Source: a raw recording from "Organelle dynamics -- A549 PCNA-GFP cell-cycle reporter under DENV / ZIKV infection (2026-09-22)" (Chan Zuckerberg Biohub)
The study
Live A549 human lung adenocarcinoma cells, endogenously tagged with PCNA-GFP, were left uninfected or infected with Dengue or Zika virus at MOI 5 (70,000 cells seeded per well) and imaged in 3D on the mantis correlative label-free and light-sheet microscope. The collection records organelle and cell-cycle dynamics with and without infection.

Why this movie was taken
It is one of 28 uninfected control fields, for comparison with 28 Dengue and 28 Zika fields; it was not chosen for any event. Left: fluorescence, white = PCNA, a reporter of S-phase replication foci. Right: label-free phase of the same field, one plane. 91 frames, 30 min apart, from 3 to 48 h after the other wells were infected; 0.227 µm per pixel. No virus was added here, and no channel reports infection. Fluorescence is a projection that may not span the cells' whole depth, reduced in size and shown at gamma 0.55 with fixed contrast; the brightest parts can saturate. Bleaching, drift and focus are uncorrected. Virtual-stain channels are not shown. Fields of one well may overlap, so they are not independent replicates.

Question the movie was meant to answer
How do PCNA signal, cell-cycle state and cell appearance behave over about two days without infection?

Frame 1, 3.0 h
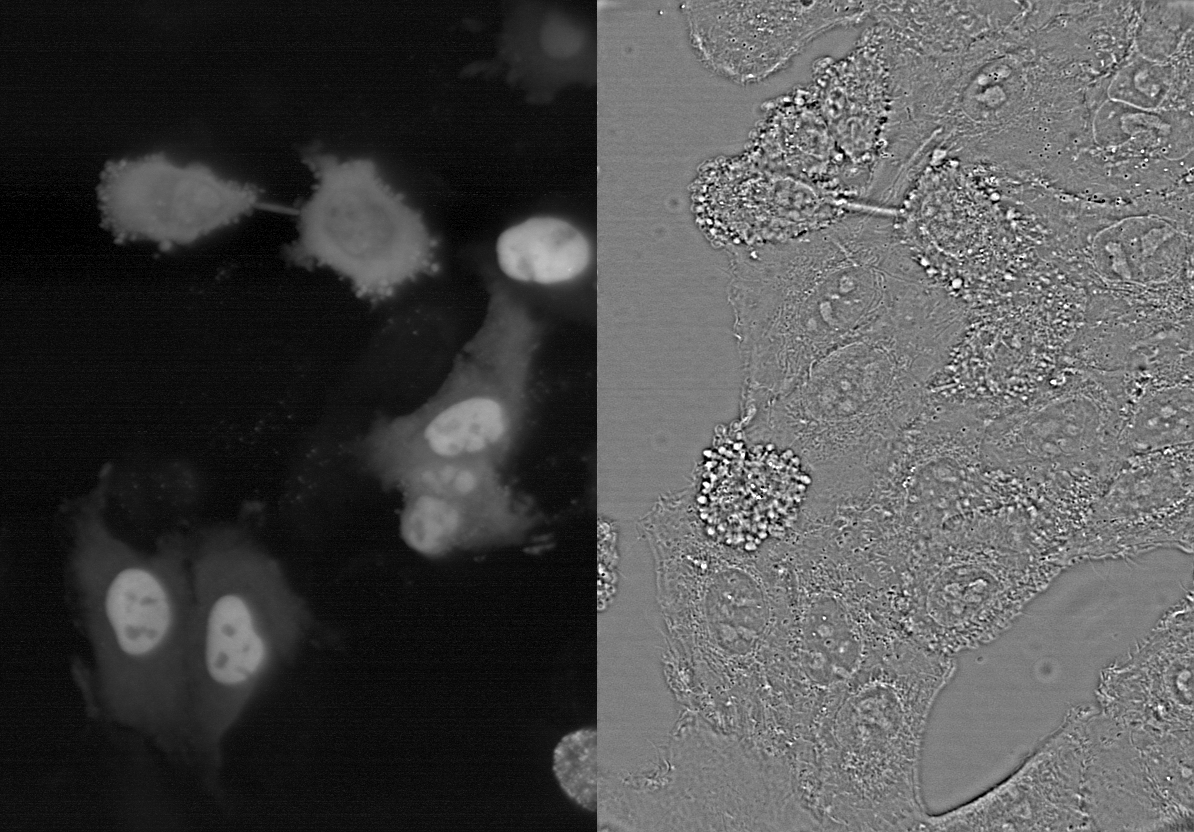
These A549 lung carcinoma cells grow as a flat epithelial sheet with open gaps to spread into. PCNA, the ring-shaped clamp that tethers DNA polymerases to DNA, is known to gather into foci at replication sites in S phase, lie diffusely in the nucleoplasm in G1 and G2, and disperse through the cell when the nuclear envelope breaks down at mitosis. With no virus added, this field shows baseline cycling. Phase reveals many more nuclei than carry clear PCNA signal, so the reporter follows only a subset of cells.

That subset is out of step. Two neighbours near the free edge are probably daughters finishing cytokinesis: a thin, straight bridge joins them, their surfaces are knobbly, and PCNA still fills their cytoplasm with little nuclear enrichment. Below, two adjacent cells, possibly sisters, hold PCNA smoothly in the nucleus except in the nucleoli, which fits G1 or G2. A nucleus at the lower edge of the field is finely speckled, suggesting S phase. Another PCNA-positive region contains several small nuclear bodies beside larger nuclei, perhaps micronuclei from an earlier faulty division. One rounded, heavily blebbed cell without evident PCNA signal could be mitotic or dying; a single frame cannot say which.

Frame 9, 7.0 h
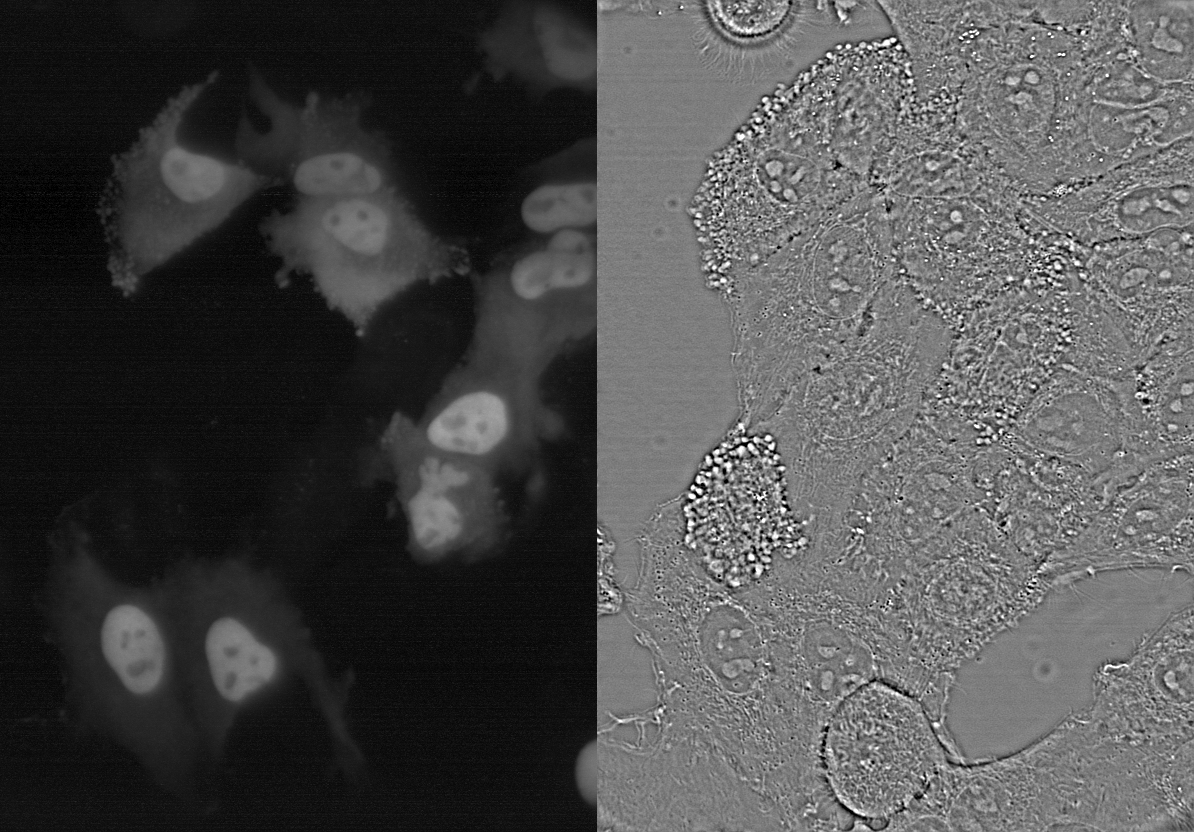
The PCNA-positive cell beside the bridged pair completes mitosis, which makes its bright, smooth nucleus at 3.0 h a G2 nucleus in hindsight. By 4.5 h it is two round daughters with PCNA dispersed through them; at 5.0 h they are flattening and re-importing PCNA into new nuclei, and one settles against a cell of the bridged pair. That pair loses its bridge by 6.5 h, probably through abscission, and enriches PCNA in its nuclei more slowly, consistent with early G1.

The speckled nucleus at the field edge shows coarser foci at 5.0 h, keeps only a few spots at 5.5 h and is smooth by 6.5 h, as expected when late S phase gives way to G2. The suspected micronuclei now look joined to the larger nucleus, so a lobed nucleus fits better. Two cells without evident PCNA have rounded, one with retraction fibres, probably entering mitosis. The blebbed cell stays undivided for four hours, making normal mitosis unlikely, but death is unproven.

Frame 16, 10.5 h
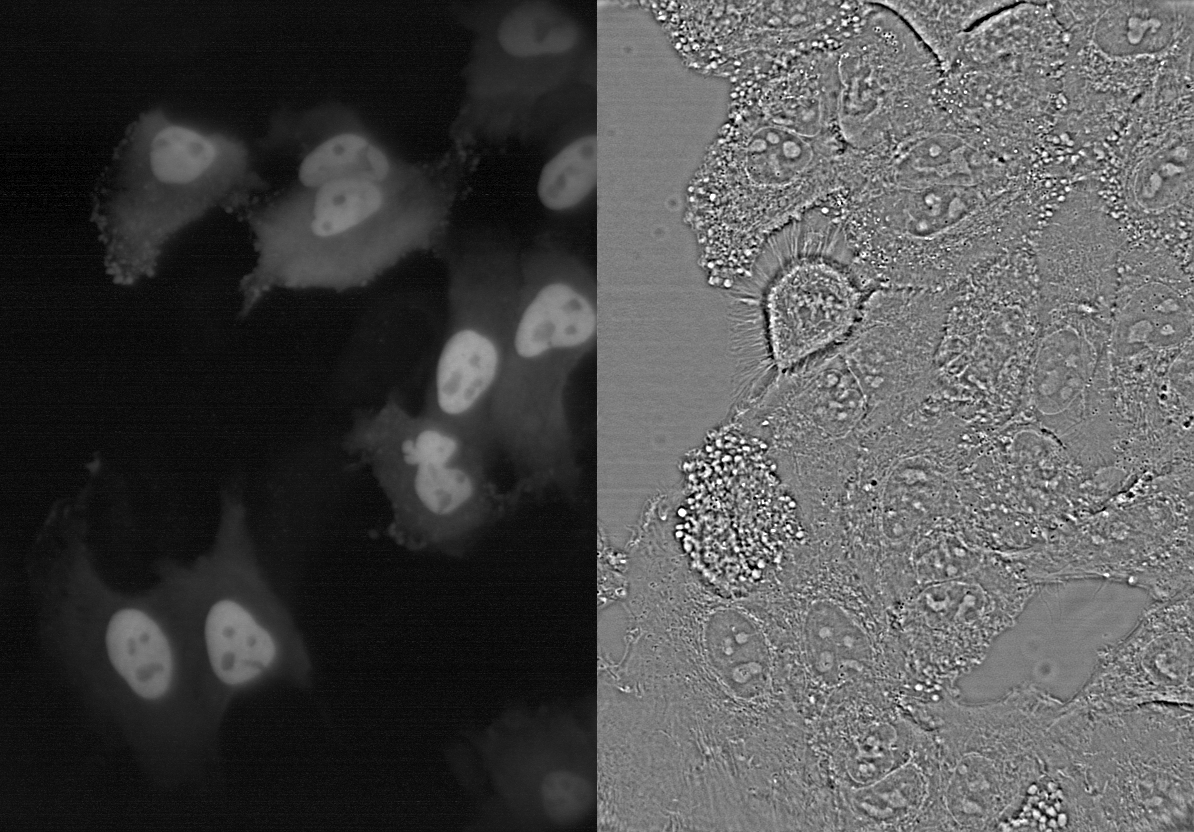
Mitosis now dominates the sheet, in cells without evident PCNA signal and in one that carries it. Both cells rounded at 7.0 h, one beside the gap and one at the upper edge, are pairs of blebbing daughters by 7.5 h. A second cell beside the gap rounds up at 7.5 h and is a blebbing pair by 8.0 h. Near the free edge, a cell whose nucleoli fade by 7.0 h pulls in at 7.5 h, is two cells at 8.0 h and holds two side-by-side nuclei from 9.0 h, so it divides too. Its neighbour loses its nucleoli by 10.0 h and rounds on retraction fibres at 10.5 h, fitting prophase and mitotic entry. Another pair appears near the upper edge at 10.0 h. The blebbing probably reflects cortical contractility as daughters leave mitosis and re-spread.

The PCNA-positive cell at the field edge that left S phase near 5.5-6 h rounds by 8.5 h with PCNA dispersed, blebs at 9.0 h and has a new PCNA-filled nucleus by 10.0 h, so its G2 lasted about 3 h. The other recently divided cells keep smooth nuclei with substantial cytoplasmic PCNA, consistent with G1, and the lower pair shows no foci. The lobed nucleus persists, and the long-blebbed cell has not divided.

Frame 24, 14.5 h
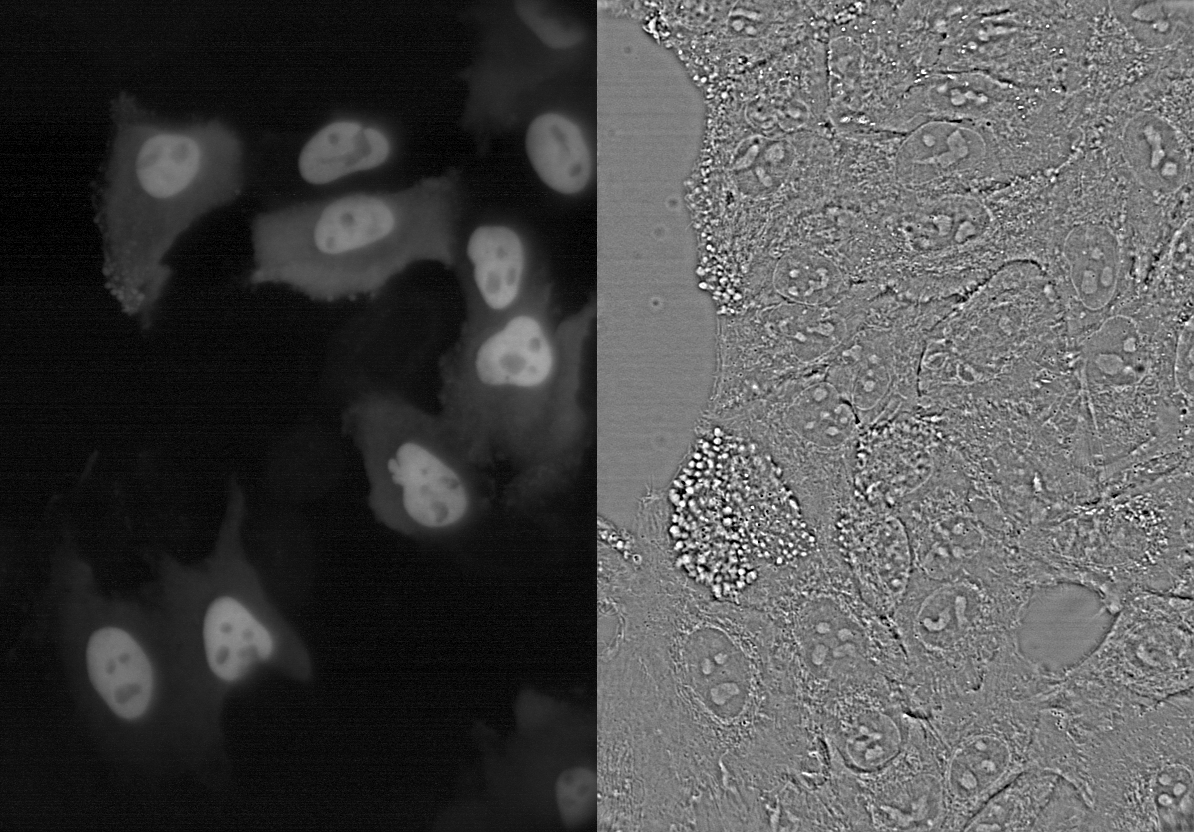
Division continues, mostly outside the clearly PCNA-positive subset. The free-edge cell that rounded on retraction fibres is two flattening cells by 11.0 h, with two new nuclei visible by 11.5-12.0 h, so it passed through mitosis within about half an hour. A cell beside the lobed-nucleus cell is round at 12.0 h, has become two blebbing daughters by 12.5 h and re-spreads from 13.0 h. Faint fluorescence appears where it rounds, so it may hold a little PCNA, though autofluorescence could explain that.

The sheet is also closing its internal gap, which shrinks from about 560 to 220 square micrometres and rounds as bordering cells advance, probably by spreading with some edge contraction.

PCNA-positive nuclei still exclude nucleoli and show no clear foci, so no S-phase entry is evident. Two bright nuclei shift past each other: the daughter born at 4.5 h comes to lie beside the lobed-nucleus cell, and the older bright nucleus moves up. The overlapping upper pair separates, showing that only one of those cells has strong cytoplasmic PCNA. The lobed nucleus becomes more compact but keeps its buds, which supports one continuous nucleus. The long-blebbed cell coarsens without dividing; degeneration is likelier but unproven.

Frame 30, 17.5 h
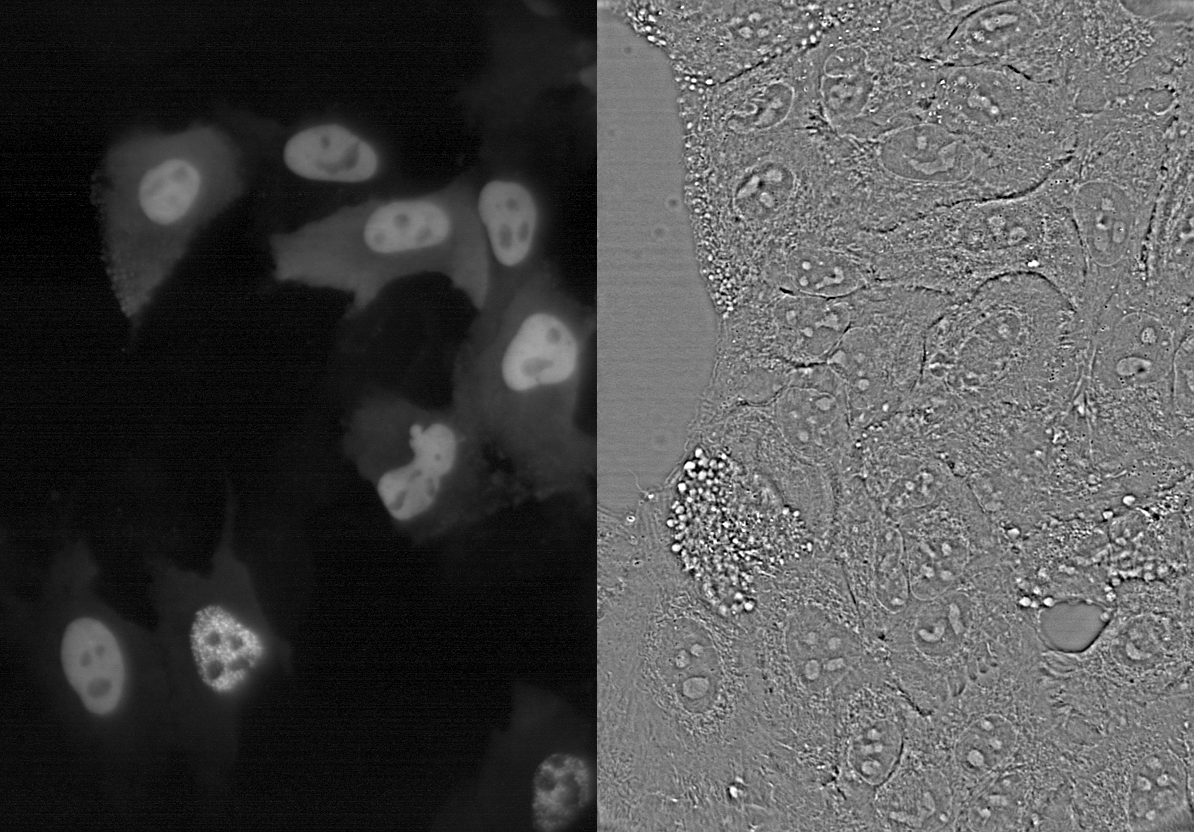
Two PCNA-positive cells enter S phase within half an hour of each other. The nucleus at the lower edge of the field is smooth at 15.5 h and full of foci at 16.0 h; it formed in the division seen there near 9 h, so its G1 lasted only about 7 h. One cell of the lower pair follows: its nucleus is still smooth at 16.0 h, carries many bright foci by 16.5 h and keeps them through 17.5 h, as expected when PCNA is loaded at replication sites. The number and spread of foci argue against a few repair sites. Its long smooth state was therefore probably G1 rather than G2. Its neighbour stays smooth, so if they are sisters, their G1 lengths differ.

Beside the internal gap, a cell without evident PCNA contracts at 15.5 h, rounds at 16.0 h and forms two daughters by 16.5 h, which then bleb and re-spread. Closure of the gap stalls during the rounding, then resumes as they spread.

The lobed nucleus develops a deep waist by 15.5-16.0 h, yet PCNA stays nuclear, suggesting squeezing or a weakened envelope rather than mitosis. The long-blebbed cell persists.

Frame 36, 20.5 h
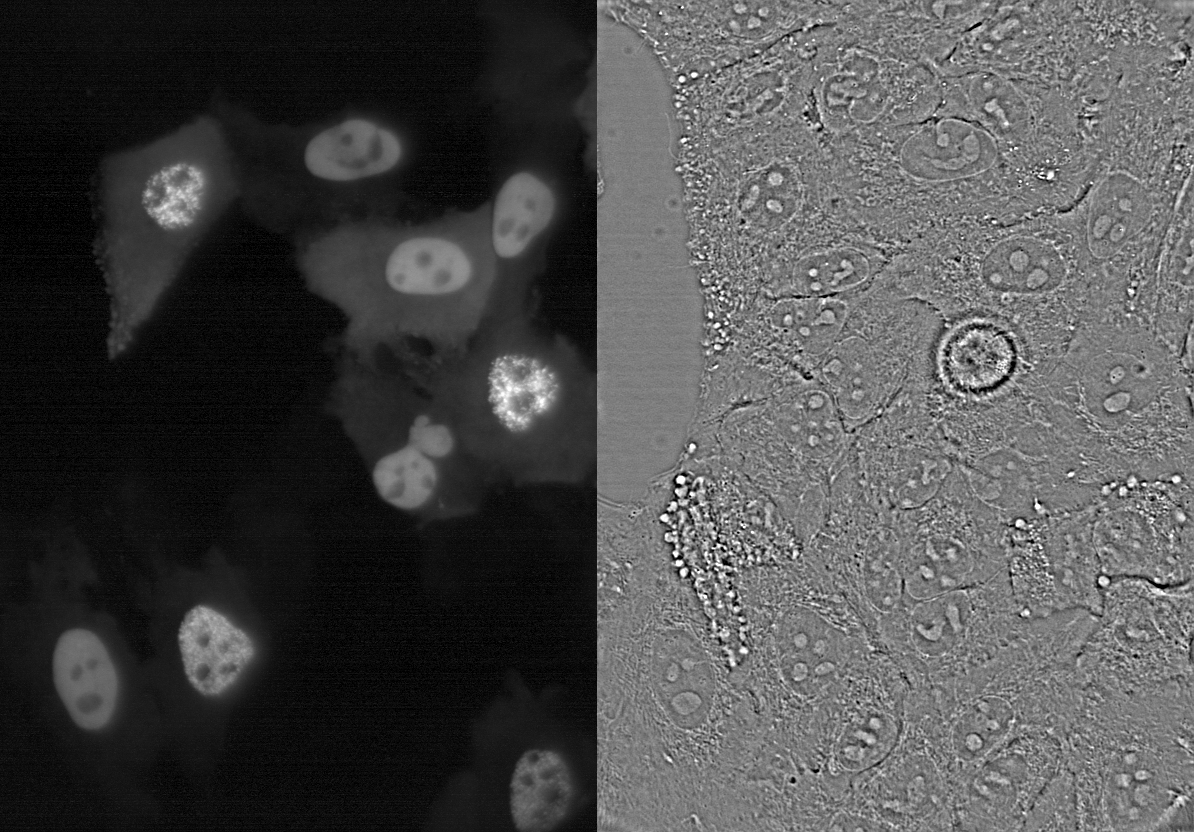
Two more PCNA-positive cells enter S phase. The brightest nucleus, beside the lobed-nucleus cell, is smooth at 19.0 h and full of foci at 19.5 h, which brighten by 20.0 h; the cell at the free edge is only faintly grainy at 19.5 h and follows at 20.0 h. Traced back, the brightest nucleus belongs to one daughter of the division at 4.5 h, so its G1 lasted about 15 h. The free-edge cell comes from the bridged pair, so at least 17 h separate its birth from replication. The switch takes about one frame, as expected if many origins fire nearly together and load PCNA. The lower S-phase nucleus still replicates after four hours with finer, dimmer foci, while its neighbour stays smooth.

A large cell without evident PCNA rounds up by 19.0 h, probably for mitosis, but is still undivided at 20.5 h, longer than earlier divisions here; a delayed metaphase is possible. Fluorescent neighbours extend ragged margins into the area it vacated. The internal gap has closed.

The lobed nucleus narrows into two bodies, with any remaining bridge unclear, so its continuity is now uncertain; neither shows foci. The long-blebbed cell elongates along the edge, making simple degeneration less certain.

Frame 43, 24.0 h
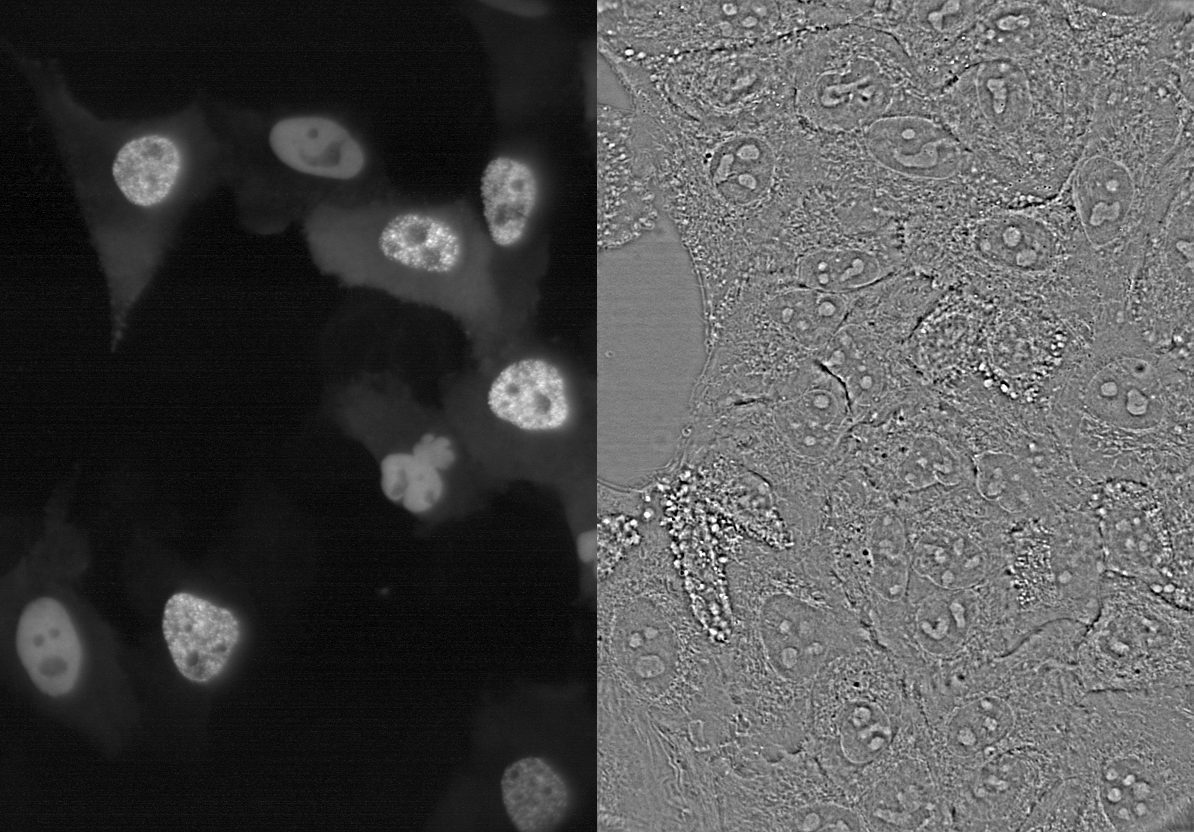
Two more PCNA-positive cells cross from G1 into S phase. The upper nucleus farthest from the free edge is faintly grainy at 21.0 h and full of foci by 21.5 h, while its neighbour with strong cytoplasmic PCNA stays smooth to 23.0 h, mottles at 23.5 h and carries intense foci at 24.0 h. Cells that entered at 19.5-20.0 h now show finer, denser foci in larger-looking nuclei, probably as replication spreads to more of the genome. The lower S-phase nucleus still has foci after 7.5 h; its smooth neighbour remains unreplicating.

The long-rounded cell divides between 21.0 and 21.5 h, confirming a slow but completed mitosis. Its daughters re-spread by 23.0 h, and the fluorescent neighbours' ragged margins withdraw, suggesting the daughters reclaim the space.

The free-edge cell extends a thin process while replicating, so S phase does not stop protrusion. The lobed nucleus gathers into touching buds without foci, making full separation less likely. The blebbed cell persists.

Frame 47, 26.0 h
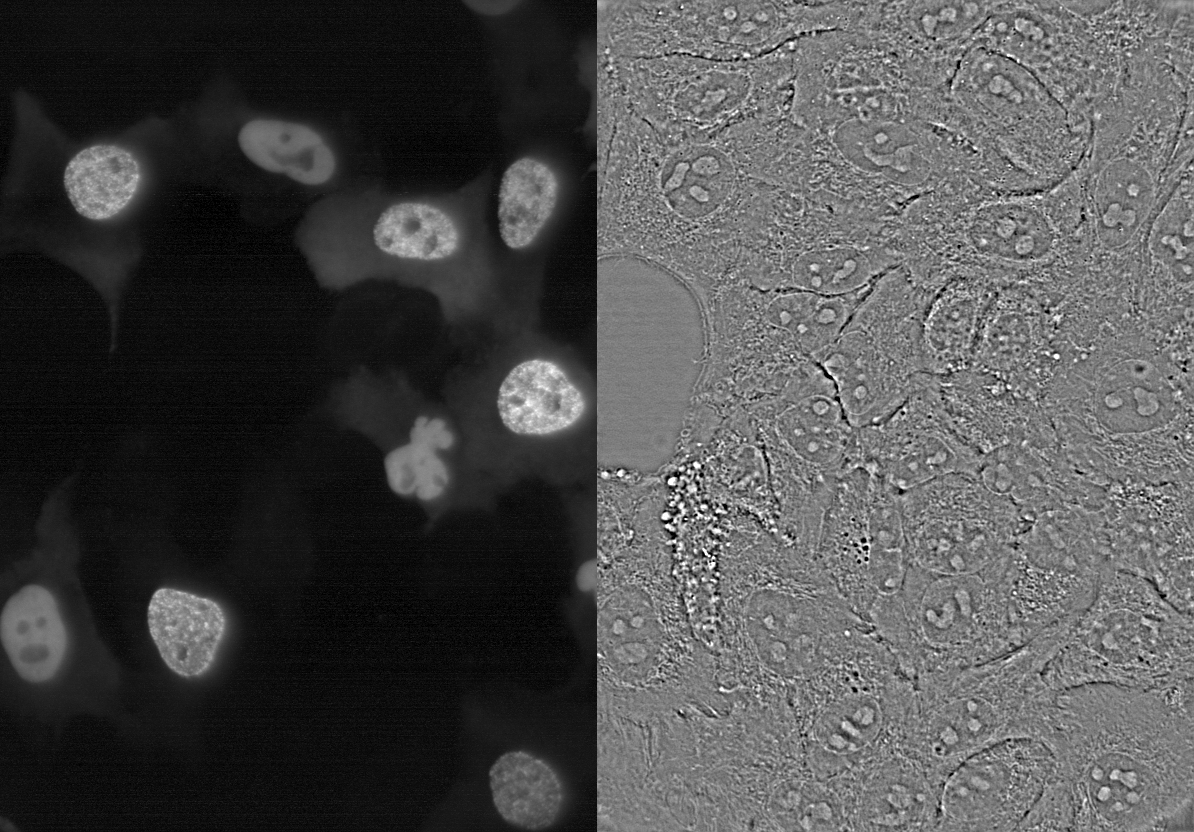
The replicating cells move further into S phase, with no clear new entry. The cell with strong cytoplasmic PCNA, which began last, changes from separate, intense foci at 24.0 h to a denser, finer pattern by 25.5-26.0 h, repeating the change its neighbours made and probably reflecting more active replication sites. The lower S-phase nucleus still has foci after about 9.5 h; some now seem to line its rim, perhaps a shift toward later-replicating peripheral chromatin. Its neighbour, the upper smooth nucleus and the touching lobed buds show no foci.

The free-edge replicating cell migrates outward: its nucleus moves that way while its inward process thins to a thread with a nearly stationary tip, like a trailing tail still held by adhesions. It also shortens its long outer process. The edge gap shrinks mostly from its upper end as bordering cells spread into it. The daughters of the slow mitosis lose much of their coarse granularity and keep flattening side by side. The blebbed cell persists.

